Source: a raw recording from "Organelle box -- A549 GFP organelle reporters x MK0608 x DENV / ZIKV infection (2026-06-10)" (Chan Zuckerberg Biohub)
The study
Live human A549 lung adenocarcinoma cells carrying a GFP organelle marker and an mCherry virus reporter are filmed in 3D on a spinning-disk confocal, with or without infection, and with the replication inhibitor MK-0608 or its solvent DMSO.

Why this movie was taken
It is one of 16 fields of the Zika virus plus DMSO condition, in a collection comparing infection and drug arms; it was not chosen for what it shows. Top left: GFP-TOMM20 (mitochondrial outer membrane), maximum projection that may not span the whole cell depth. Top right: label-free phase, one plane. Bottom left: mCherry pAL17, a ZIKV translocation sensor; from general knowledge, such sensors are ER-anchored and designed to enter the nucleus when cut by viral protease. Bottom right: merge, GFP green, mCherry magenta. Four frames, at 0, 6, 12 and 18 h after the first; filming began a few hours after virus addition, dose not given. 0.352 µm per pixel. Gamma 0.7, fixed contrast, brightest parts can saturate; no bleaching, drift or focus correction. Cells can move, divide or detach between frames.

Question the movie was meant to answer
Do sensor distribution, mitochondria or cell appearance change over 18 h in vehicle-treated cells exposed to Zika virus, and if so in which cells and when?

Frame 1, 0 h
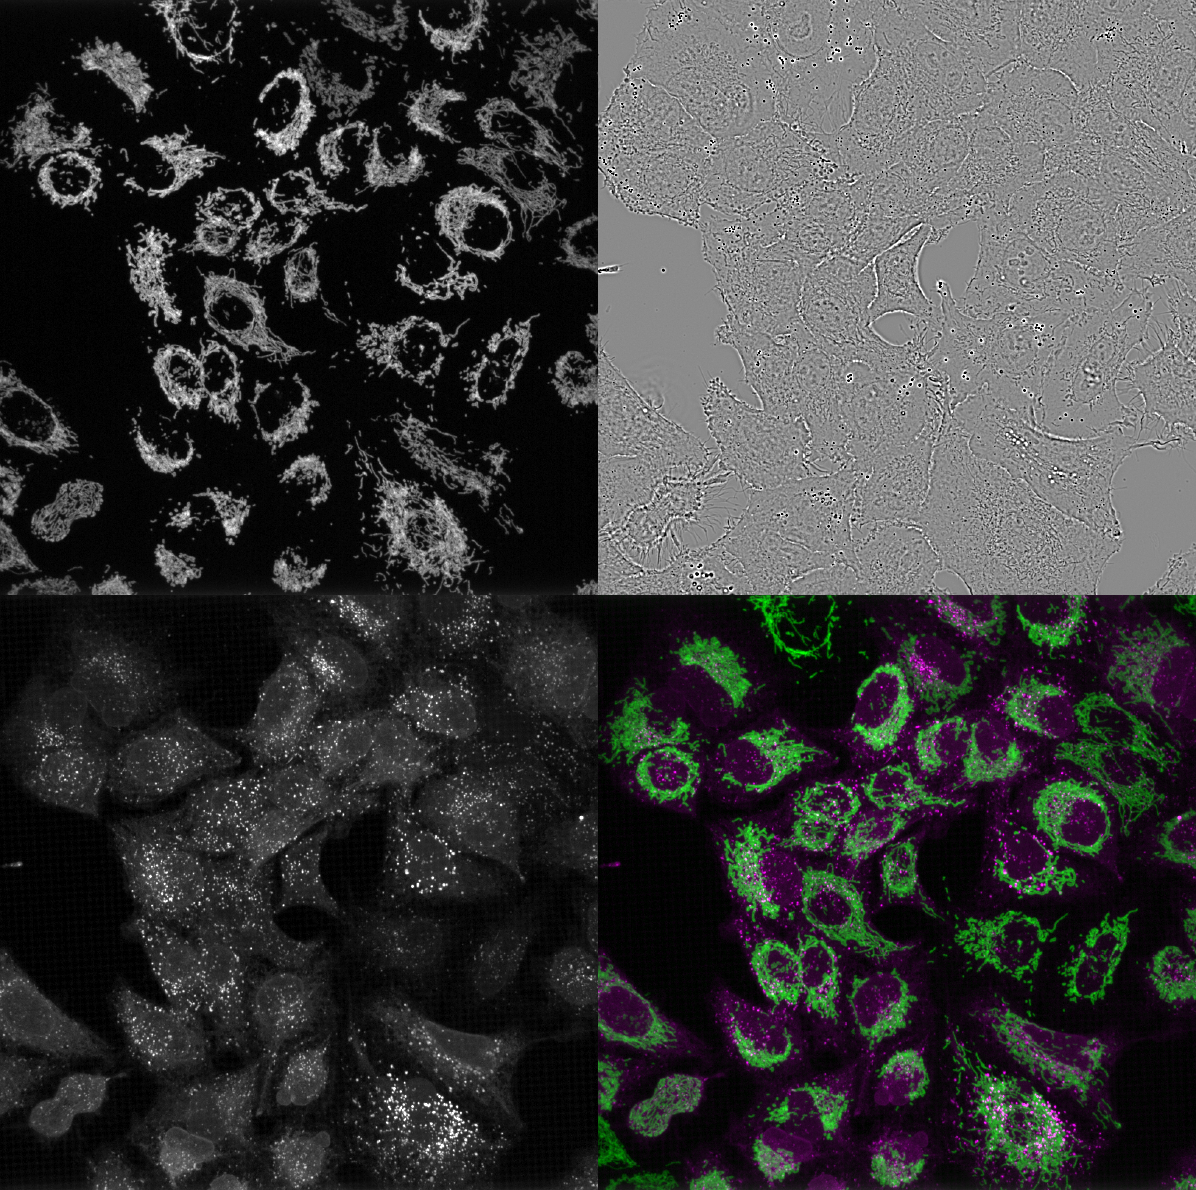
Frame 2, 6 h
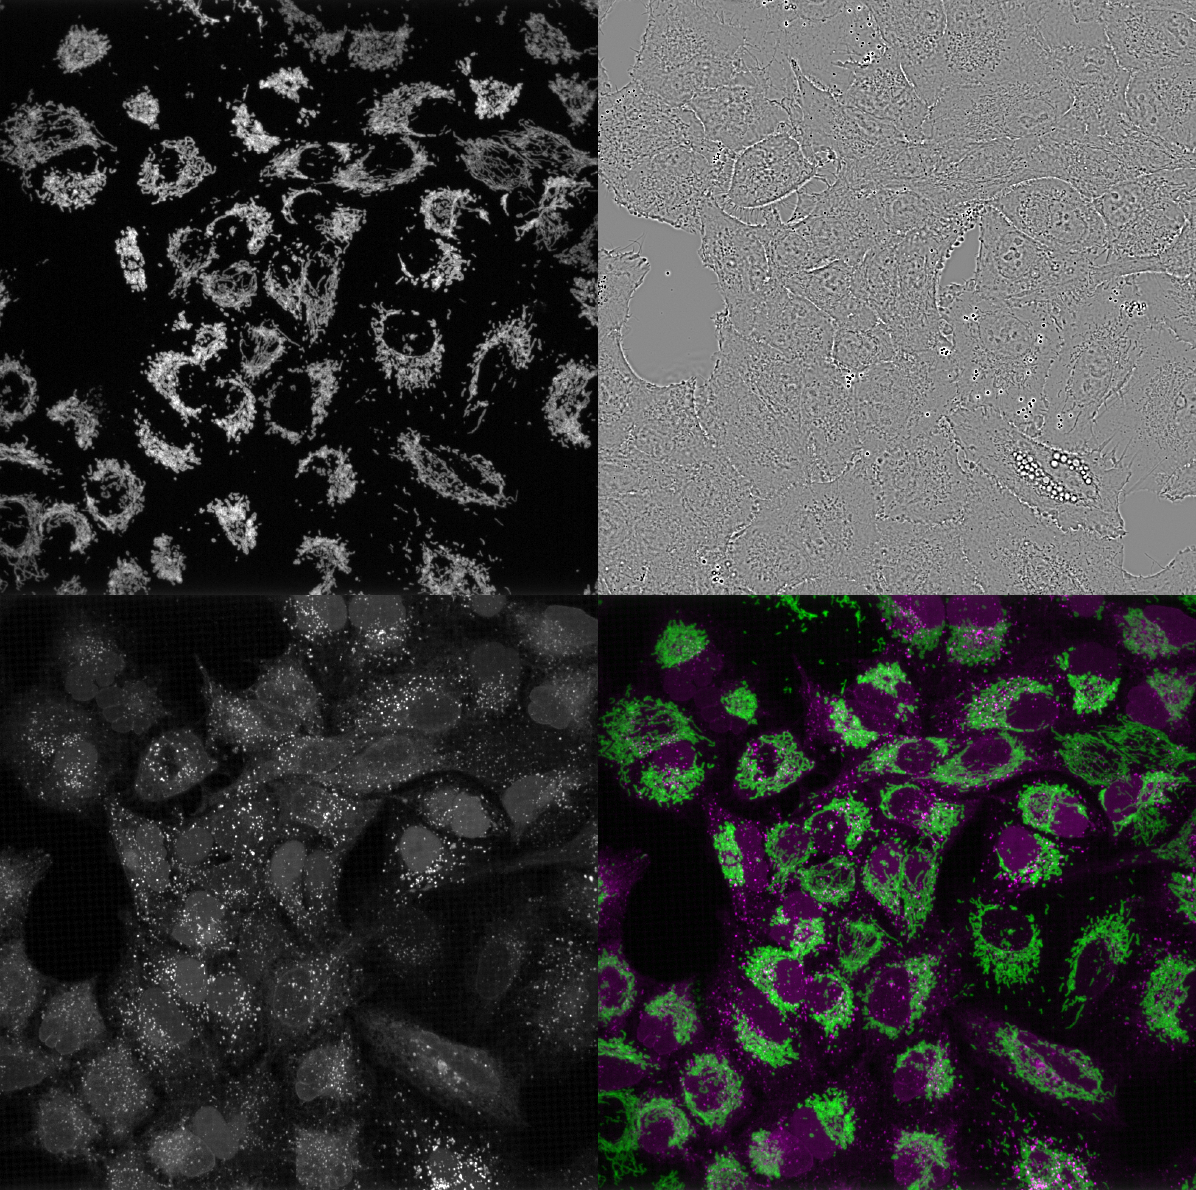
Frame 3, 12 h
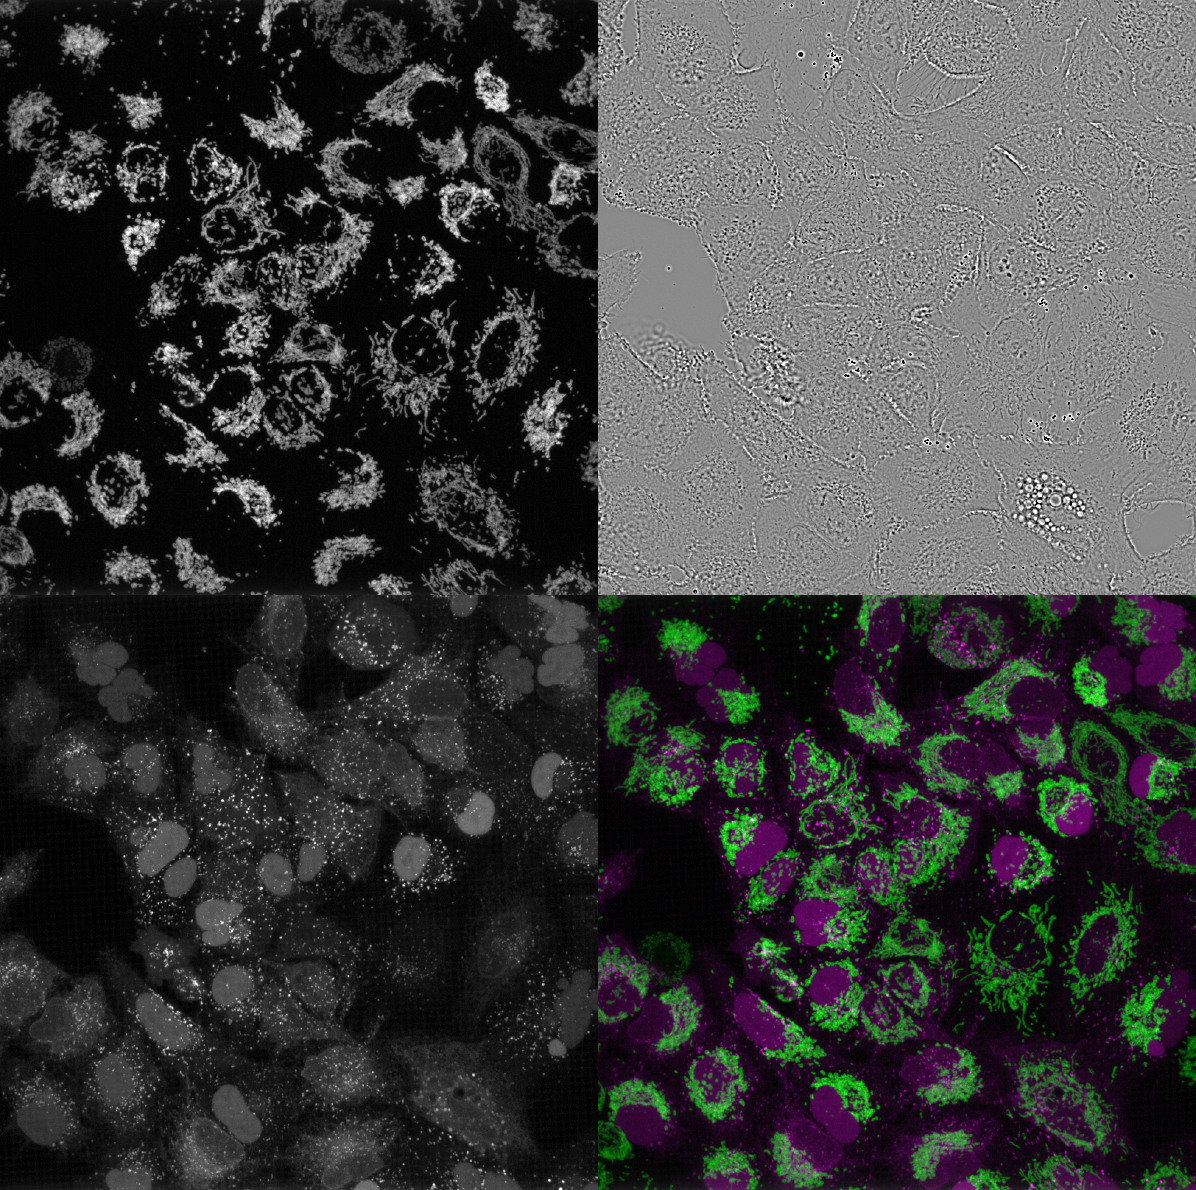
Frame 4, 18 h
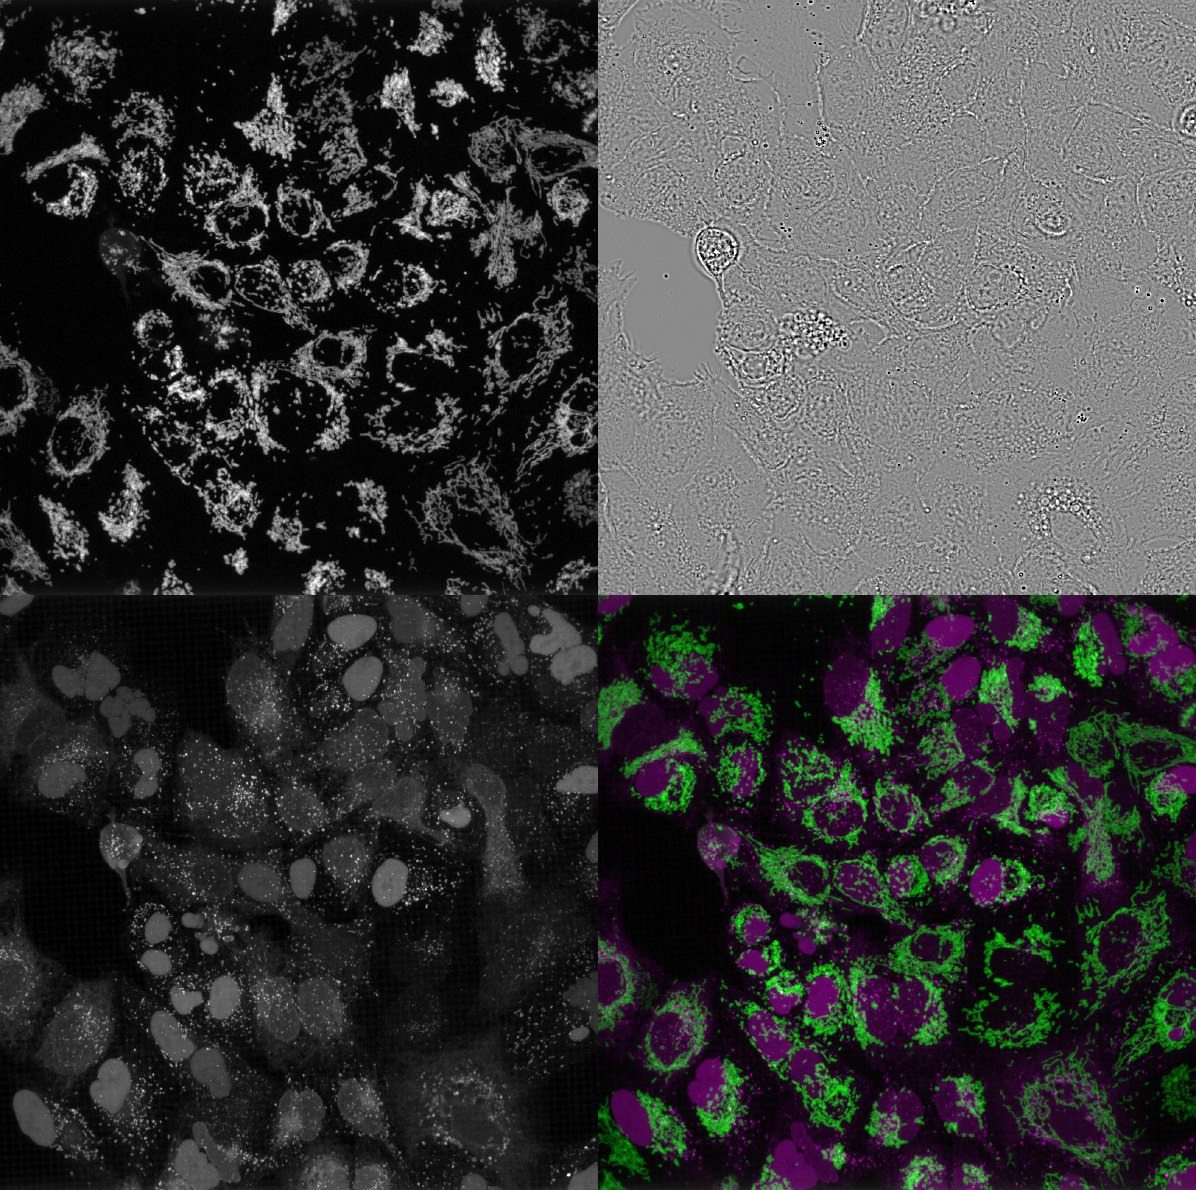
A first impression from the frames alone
Large phase-bright bodies appear, coarsen and partly disappear in one cell that stays attached without nuclear sensor fill. A few small bodies at 0 h become many round ones by 6 h. They cluster around the nucleus at 12 h, and fewer, fainter ones remain at 18 h, while the mitochondria stay tubular. The course suggests a reversible response, such as endolysosomal or macropinocytic vacuolation, ER swelling or lipid storage. It may be an early response to virus uptake in a cell that resists or delays productive infection, but that is a guess. It is a single cell, and the apparent reversal depends on one phase plane.

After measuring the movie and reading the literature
One Zika-exposed cell fills with round vacuoles
In a well given Zika virus, one attached lung cell fills with round, probably watery vacuoles within six hours while its infection sensor stays out of the nucleus; their fading at 18 hours coincides with a change of focus, so recovery is not shown.

What could not be tested comes first. Reversal needs other phase planes, origin needs ER and endolysosomal markers, cause needs viral staining and more infected wells. None is available.

Seen. One elongated, attached cell in a Zika-exposed field builds up round bright bodies beside its nucleus: few at 0 h, rows at 6 h, a cluster with larger ring-like bodies at 12 h, a fainter arc at 18 h. Shape-tested counts are 15, 32, 38, 17 and median size rises from 1.0 to 1.4 µm, then falls to 1.2. This is one cell.

Nature. Phase is negatively correlated with TOMM20 (about -0.12), so mitochondria are dark and the bright bodies are probably watery. GFP is depleted at body centres at 0-12 h, which would fit lipid as well; at 18 h it is not. mCherry goes partly against simple exclusion: it is raised at body positions at 0 and 18 h and neutral at 6 and 12 h, with one clear hole at 12 h. That leans towards endolysosomes over ER, without deciding.

Reversal. At 18 h the phase plane is softer field-wide and vacuoles remain. A single excerpted plane could produce the fall, and could affect part of the rise.

Infection. The focal nucleus never fills (ratio 0.81-1.06). Filled nuclei rise from 1 to 22 here and 1 to 27 in C5_1, against 0-2 in uninfected frames and 8 at 18 h under MK-0608 with virus. In C5_1, a vacuolated cell with ratio 1.04 at 12 h lies where a filled nucleus (2.6) is seen at 18 h; identity is inferred and its mitochondria, unlike the focal cell's, are fragmented. This argues against resistance, from one case.

Repeats. Strict clusters: 5 of 8 infected-vehicle frames, 0 of 16 control frames. Against a virus link: one infected well; the detector misses the focal cell at 0 and 18 h; uninfected fields hold isolated bodies of similar size, and one uninfected cell has several at 18 h. I put the link near even.

Literature. Zika-associated vacuolation is established; the nearest paper opened is a review, citing Monel 2017, which could not be opened. Progenitors and myoblasts show it too. Reversible vacuoles after heavy uptake are known for BK polyomavirus. Only the order of vacuoles and sensor signal in A549 was not found in print, from few searches.

Verdict. Real vacuole-like bodies of a known kind; the virus link is plausible but unproven, reversal is not shown, resistance is not supported.

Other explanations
1) Origin: endolysosomal/macropinocytic (about 50%) or dilated ER (about 25%), rest undecided. For endolysosomal: mCherry is raised at body positions at 0 and 18 h and bright puncta adjoin vacuoles at 12-18 h; that puncta are lysosomal is a guess. For ER: published Zika vacuoles are ER-derived. Against ER: no sensor lining found, though resolution may hide it. Markers needed; not runnable here.
2) Vacuolation unrelated to virus: about 45%. For: a few bright bodies in an uninfected cell at 18 h, rarity, presence at 0 h. Against: 0 of 16 control frames with strict clusters.
3) Lipid droplets: about 15-20%. For: round, GFP-excluding. Against: lipid should share the dark, high-index contrast of mitochondria.
4) True reversal by 18 h: about 25%. For: C5_1 cell also shows few vacuoles at 18 h. Against: focus softening explains the fading; C5_1 looks soft too (by eye).
5) Splice, drift or display artefact for the appearance: under 3%. Bodies lie in one trackable cell, with GFP gaps at 0-12 h. Single-plane excerpting cannot easily create dozens of round bodies, but it can change counts and sizes; part of the rise could be plane choice.

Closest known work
Nearest opened: PMC6971992 (passages read), a review saying time-lapse and electron microscopy of ZIKV-infected cells showed extensive ER-derived vacuoles leading to paraptosis-like death (Monel 2017). Same: time-lapse vacuolation with ZIKV. Differs: ER origin and death reported; no sensor timing in the passages read. Left as new: only the possible order, vacuoles before or without sensor translocation, in A549.
PMC5470047 (Monel 2017; tried, not in the open collection): closest primary result, known only through citing papers.
PMC9555206 (passages read): ZIKV-infected neural progenitors, vacuoles at 9, 16 and 72 h; 217 of 247 infected cells vacuole-positive. Differs: cell type; electron microscopy.
PMC7508361 (passages read): paraptosis-like vacuolation in ZIKV-infected myoblasts, 48 h. Differs: cell type, fixed.
PMC7697661 (abstract only): vacuoles in ZIKV-infected neural progenitors.
PMC9640912 (passages read): ER-anchored protease-cut reporter enters the nucleus from about 8 h, half-maximum about 14 h, with dengue. Same sensor logic; no match for vacuoles.
PMC11581322 (passages read): BK polyomavirus uptake causes transient vacuoles from enlarged endo/lysosomes, mainly reversed by 36 h; nearest to the 'uptake' idea, but another virus, very high dose, kidney cells.
PMC9431523 (searched inside): ZIKV cytopathic effect in A549 by impedance; no vacuole passage returned.

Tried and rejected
A first LoG count and a disc filter were unspecific, firing on edges and texture and often giving more hits in controls than in the infected field; they went against an infection link but do not isolate the bodies. The closed-contour, dark-rim test finds the visible focal clusters at 6 and 12 h but misses the focal cell at 0 and 18 h, so its negatives are limited. A first filled-nucleus count with one high threshold missed visible nuclei and was replaced, which still gives 0-2 in uninfected frames, a false-positive floor. ER-sensor lining was looked for and not found. Not runnable: other phase planes, organelle markers, viral staining, other infected wells.

